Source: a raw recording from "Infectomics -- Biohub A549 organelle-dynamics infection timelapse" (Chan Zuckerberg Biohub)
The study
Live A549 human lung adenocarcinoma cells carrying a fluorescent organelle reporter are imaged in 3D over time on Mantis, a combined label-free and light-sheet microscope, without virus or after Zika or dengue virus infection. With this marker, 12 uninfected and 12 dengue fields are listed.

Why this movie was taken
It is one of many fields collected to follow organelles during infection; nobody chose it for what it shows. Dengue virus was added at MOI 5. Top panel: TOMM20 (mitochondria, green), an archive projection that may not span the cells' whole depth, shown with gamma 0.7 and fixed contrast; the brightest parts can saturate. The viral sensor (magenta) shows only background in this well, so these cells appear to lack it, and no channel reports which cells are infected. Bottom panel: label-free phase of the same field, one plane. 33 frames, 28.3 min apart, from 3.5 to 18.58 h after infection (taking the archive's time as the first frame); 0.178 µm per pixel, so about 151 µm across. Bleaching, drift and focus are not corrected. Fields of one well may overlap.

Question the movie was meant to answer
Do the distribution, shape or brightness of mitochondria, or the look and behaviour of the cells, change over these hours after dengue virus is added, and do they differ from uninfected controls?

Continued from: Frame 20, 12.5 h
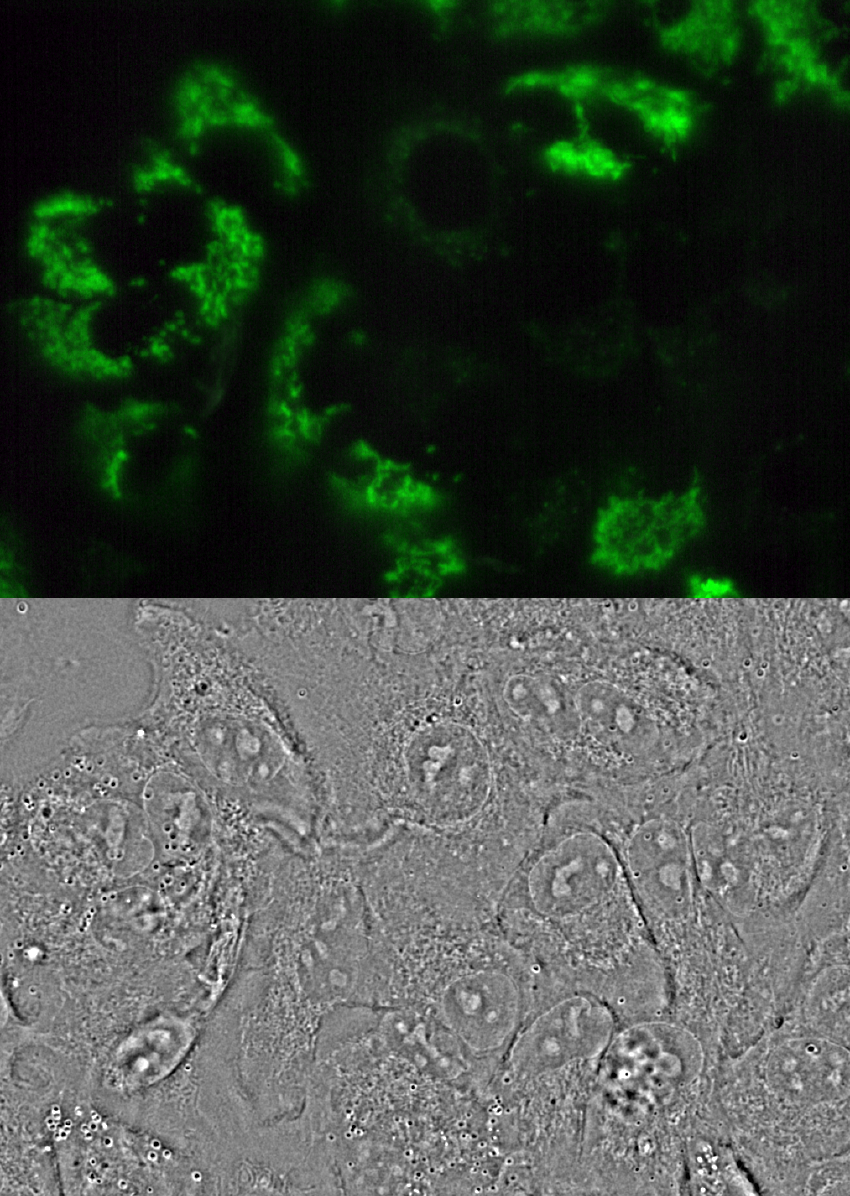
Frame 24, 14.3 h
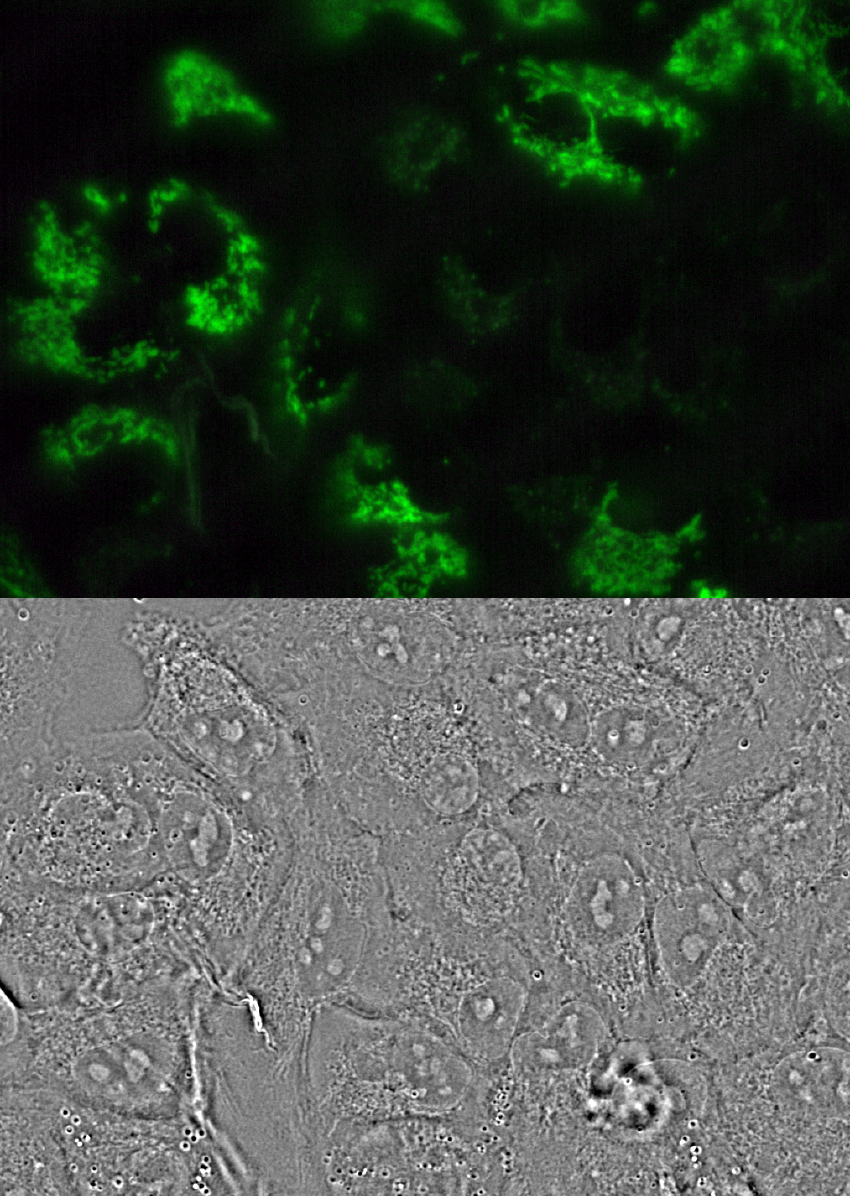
A third cell divides, the central one with dim TOMM20, and its chromosomes can be followed. By 12.9 h its smooth nuclear outline and nucleoli have given way to clumped, granular chromatin, consistent with nuclear-envelope breakdown and prometaphase. By 13.4 h it is in anaphase: two chromosome sets face each other about 12 µm apart across a clear midzone. The cell has drawn in rather than fully rounded, its concave edges anchored at points and fine fibres crossing the vacated footprint, while its dim mitochondria scatter around the spindle. By 13.9 h two flattening daughters are separated by a cleft; by 14.3 h both have small nuclei and their own faint mitochondrial cluster. Mitosis and respreading thus still take under two hours some 13–14 h after virus was added, though this cell's infection status is unknown.

The first division's lower daughter, long hazy, loses its refractility and flattens, and its mitochondria sharpen into an arc over the nucleus, further supporting thickness and depth rather than TOMM20 loss. Nearby folds carry faint, diffuse signal, probably stacked membrane or autofluorescence, not mitochondria.

The second division's upper daughter now shows sparse, short mitochondria. Fission is possible, but tubules persist elsewhere, so no shared dengue response is evident.

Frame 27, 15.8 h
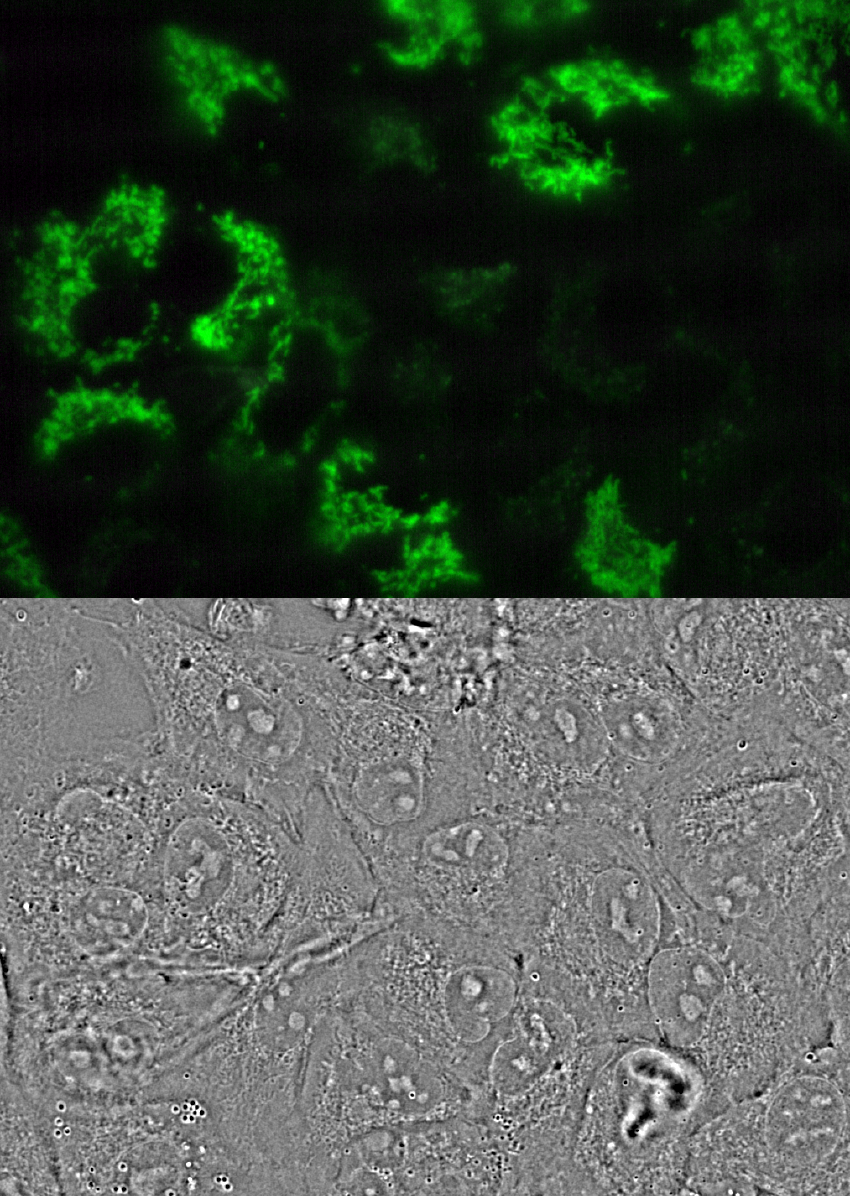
The lower-left cells are closing ranks by sliding into the smooth area between them, and the buckled folds move with them. From 14.8 h the folds swing from vertical to a crossed, nearly horizontal arrangement. The second division's upper daughter shifts its nucleus several micrometres toward the group, with its mitochondria trailing along one flank. By 15.8 h some of these look tubular and joined, weakening the fission reading. Beaded mitochondria in the crowded group at 15.3 h also give way to a mesh with threads converging on a bright knot, so no lasting fragmentation is shown.

The third pair's nuclei now hold fewer, larger nucleoli, consistent with post-mitotic nucleolar fusion.

At lower right, the tracked dying body has become a smooth-rimmed sphere with dense contents, resembling a corpse in an engulfment vacuole, although a swelling dying cell would look similar. At the top edge, a cell turns coarse and refractile by 15.8 h, within one frame interval. It may be retracting, rounding for division or dying. Its mitochondria look brighter, but signal rises at this frame in uninfected fields too, so the brightening says little. None of these changes identifies dengue.

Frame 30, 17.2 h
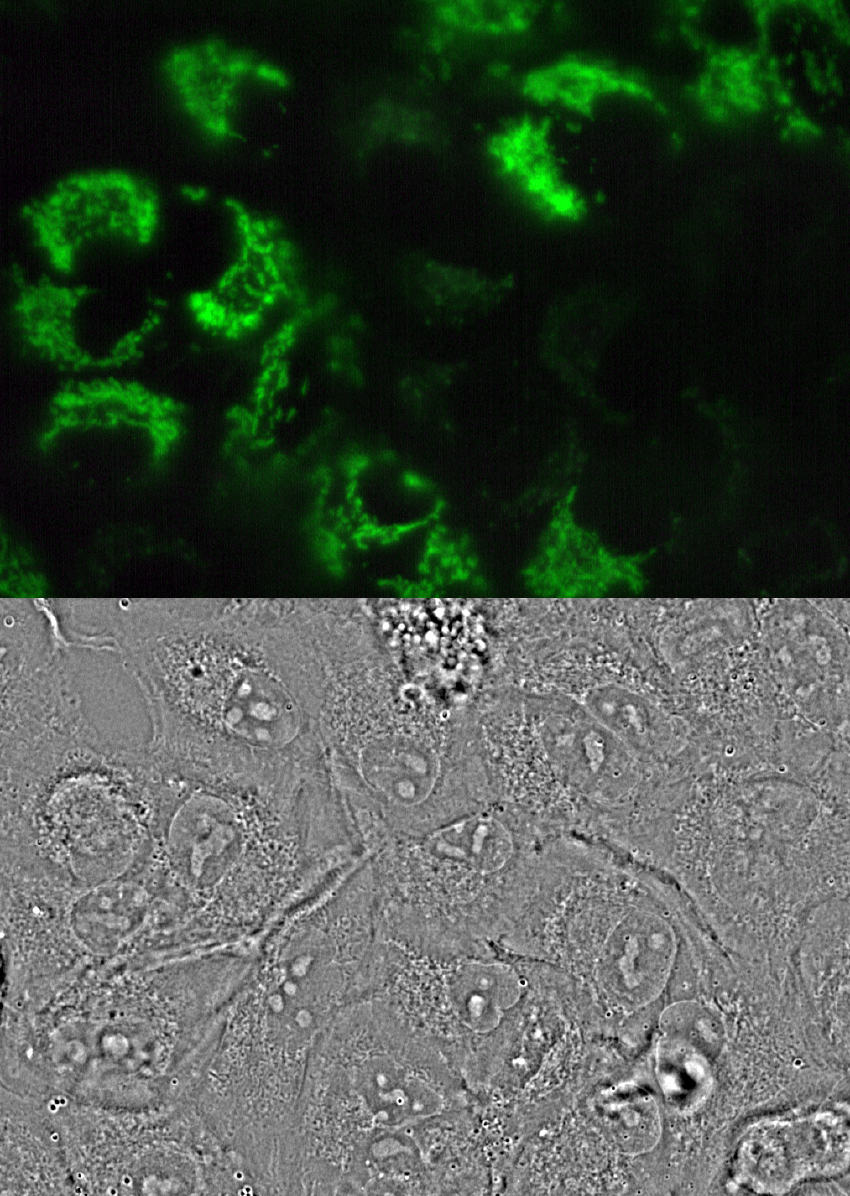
The refractile top-edge cell is now probably dying. By 16.2 h it is a round mass of bead-like blebs over a TOMM20 cluster, which dims by 16.7 h and is nearly gone by 17.2 h, through loss of signal or movement out of the imaged depth. It does not divide. Blebbing fits apoptotic actomyosin contraction, but one death cannot be assigned to dengue.

At lower right, the corpse-like sphere separates into two dense bodies, one overlying or indenting a neighbour's nucleus. This fits corpse breakup, perhaps after engulfment. In the nearby corner, a weakly labelled cell enters mitosis. Its nucleus is intact at 16.2 h; by 16.7 h the outline is lost, short chromosome-like rods fill the centre, and the thick margin draws in. By 17.2 h the cell is elongated with a dense mass toward each end, so its chromosomes have probably separated and cytokinesis is beginning.

Surviving cells keep remodelling. The upper crowded cell caps its nucleus with mitochondria, and at upper right one C-shaped array resolves into two masses as two nuclei draw together. A new fold along a right-central boundary suggests continued sliding. Mitochondria below the folds look beaded at 16.2–16.7 h, then show tubules around the nucleus, so again no lasting fragmentation.

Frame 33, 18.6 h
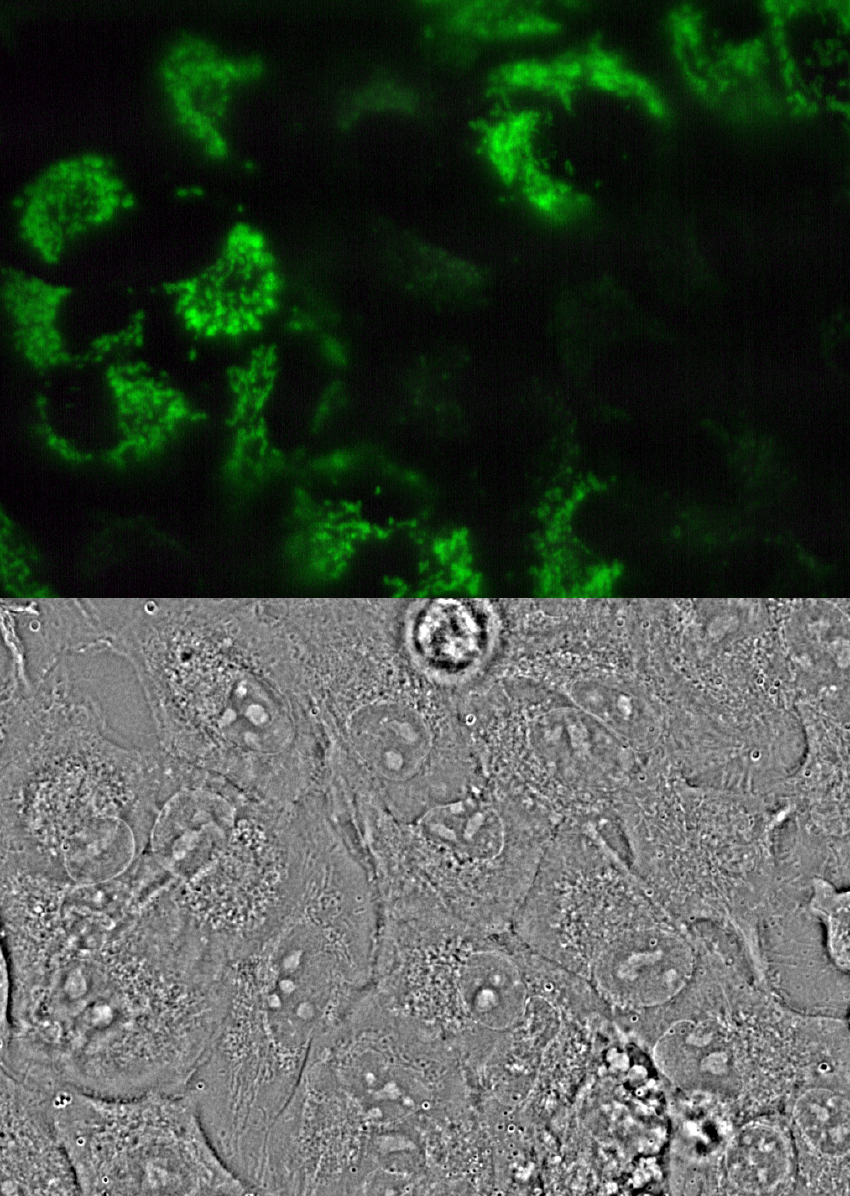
Mitosis continues as other cells die. The corner cell completes its division, forming two rounded bodies by 17.6 h, then flat daughters with small nucleoli by 18.1 h. A right-hand neighbour retracts and shows a chromosome plate at 18.1 h; by 18.6 h concave edges flank a narrow waist, probably cytokinesis.

The blebbed top-edge cell condenses into a smooth-rimmed sphere without imaged TOMM20, supporting death. Beside the corpse fragments, a labelled cell abruptly turns coarse and refractile by 18.6 h as its mitochondria border a dark area; early death or overlying debris would explain this.

In the left group, folds swing upright by 17.6 h and shrink. One mitochondrial arc swings onto its nucleus's flank, and a neighbouring mesh compacts into a fan of short mitochondria, possibly through fission, though joined tubules persist elsewhere. Short, separate mitochondria also appear in uninfected fields late in recording, so this field ends without a shared mitochondrial change that could be assigned to dengue.

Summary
These A549 cells behave as a motile, proliferating epithelial sheet in which mitochondria follow cell shape, division and nuclear position, probably along microtubules. From 3.5 to 7.3 h the sheet spread and its lower gap was closed or covered; the imaged part of the upper-left gap shrank from roughly 900 to 140 µm² by 18.6 h. The left-hand cells crowded together (9.6–11.0 h), their TOMM20-labelled mitochondria forming outward-facing arcs. The first division's daughters diverged: the upper explored the remaining gap and moved its body into it (10.1–12.5 h), while the lower grew hazy and spindle-shaped, then flattened by 14.3 h with its network sharp again. Sliding cells raised and reoriented folds between about 11.5 and 17.6 h.

Five divisions appeared: one finishing at 3.5 h, then at 6.8–8.2, 12.9–14.3 (anaphase at 13.4), 16.7–18.1 and 18.1–18.6 h, the last probably still in cytokinesis. In the first two pairs, mitochondria compacted beside each reforming nucleus, then redistributed. One cell rounded and blebbed by 5.4 h, drifted along the lower edge, and probably became the corpse seen breaking up at lower right by 17.2 h. A top-edge cell blebbed and condensed from 15.8 h. Mitochondria looked short or beaded in some cells, but tubules persisted or returned elsewhere.

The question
This movie answers partly. Mitochondrial distribution and cell behaviour clearly changed: compare the ring-like threads at 3.5 h, outward arcs at 11.0 h and compact fan at 18.6 h, with division at 7.3 h and a condensed sphere at 18.6 h. Division, migration and crowding explain most of this. No lasting, shared fragmentation or elongation appeared. Typical mitochondrial object length went from 5.7 µm (4–10 h) to 5.1 µm (14–18.6 h), against 5.4 to 4.8 and 5.6 to 6.0 µm in two uninfected fields of one well, so the small fall lies within control variation; focus affects this measure. Both controls also show divisions and gap closure, and one shows beaded mitochondria. A difference from uninfected cells is therefore not seen in this small comparison, but a subtle one is not excluded. Brightness is inconclusive: reporter level varies between cells, and steps in background (12.5–12.9 h) and signal (15.8 h) occur in the controls too.

Whether dengue contributes remains unanswered, since no cell here reports infection. In another dengue well that carries the viral sensor, its signal gathers in most nuclei by about 14 h. A published protease-released reporter does so from about 8 h, reaching half maximum near 14 h [PMC9640912]. If this sensor works similarly, infection is probably widespread here too. Reduced mitochondrial mixing in dengue-infected A549 cells was reported at 24 h [PMC4696832], so recording may stop too early.

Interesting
1. Dark-rimmed refractile vesicles, abundant in several cells at 3.5 h, look sparse by 18.6 h. Dengue-induced lipophagy depletes lipid droplets in other work [PMC3185800], but a crude count of compact bright spots fell by about 40% here between 3.5 and 11.0 h and by 30–40% in two uninfected fields. Culture conditions, secretion or focus are therefore likelier causes than virus. Lipid and lysosome dyes with full-depth phase would identify the vesicles.

2. A TOMM20 strand links the daughters in both early divisions (3.5–4.4 and 7.7 h), then fragments or vanishes. Mitochondria may be retrieved from the bridge before abscission. The strand is clear; retrieval is a guess. Faster imaging with photoactivated mitochondria and a midbody marker would show where they go.

3. A body that blebbed by 5.4 h can be followed for some 12 h until it overlies a neighbour's nucleus (12.5 h), becomes a smooth-rimmed sphere and fragments (17.2 h). Epithelial engulfment could clear corpses and perhaps carry virus between cells. I am fairly confident it is one body and unsure it is engulfed; pH-sensitive corpse dye, membrane labelling and dengue antigen staining would test it.

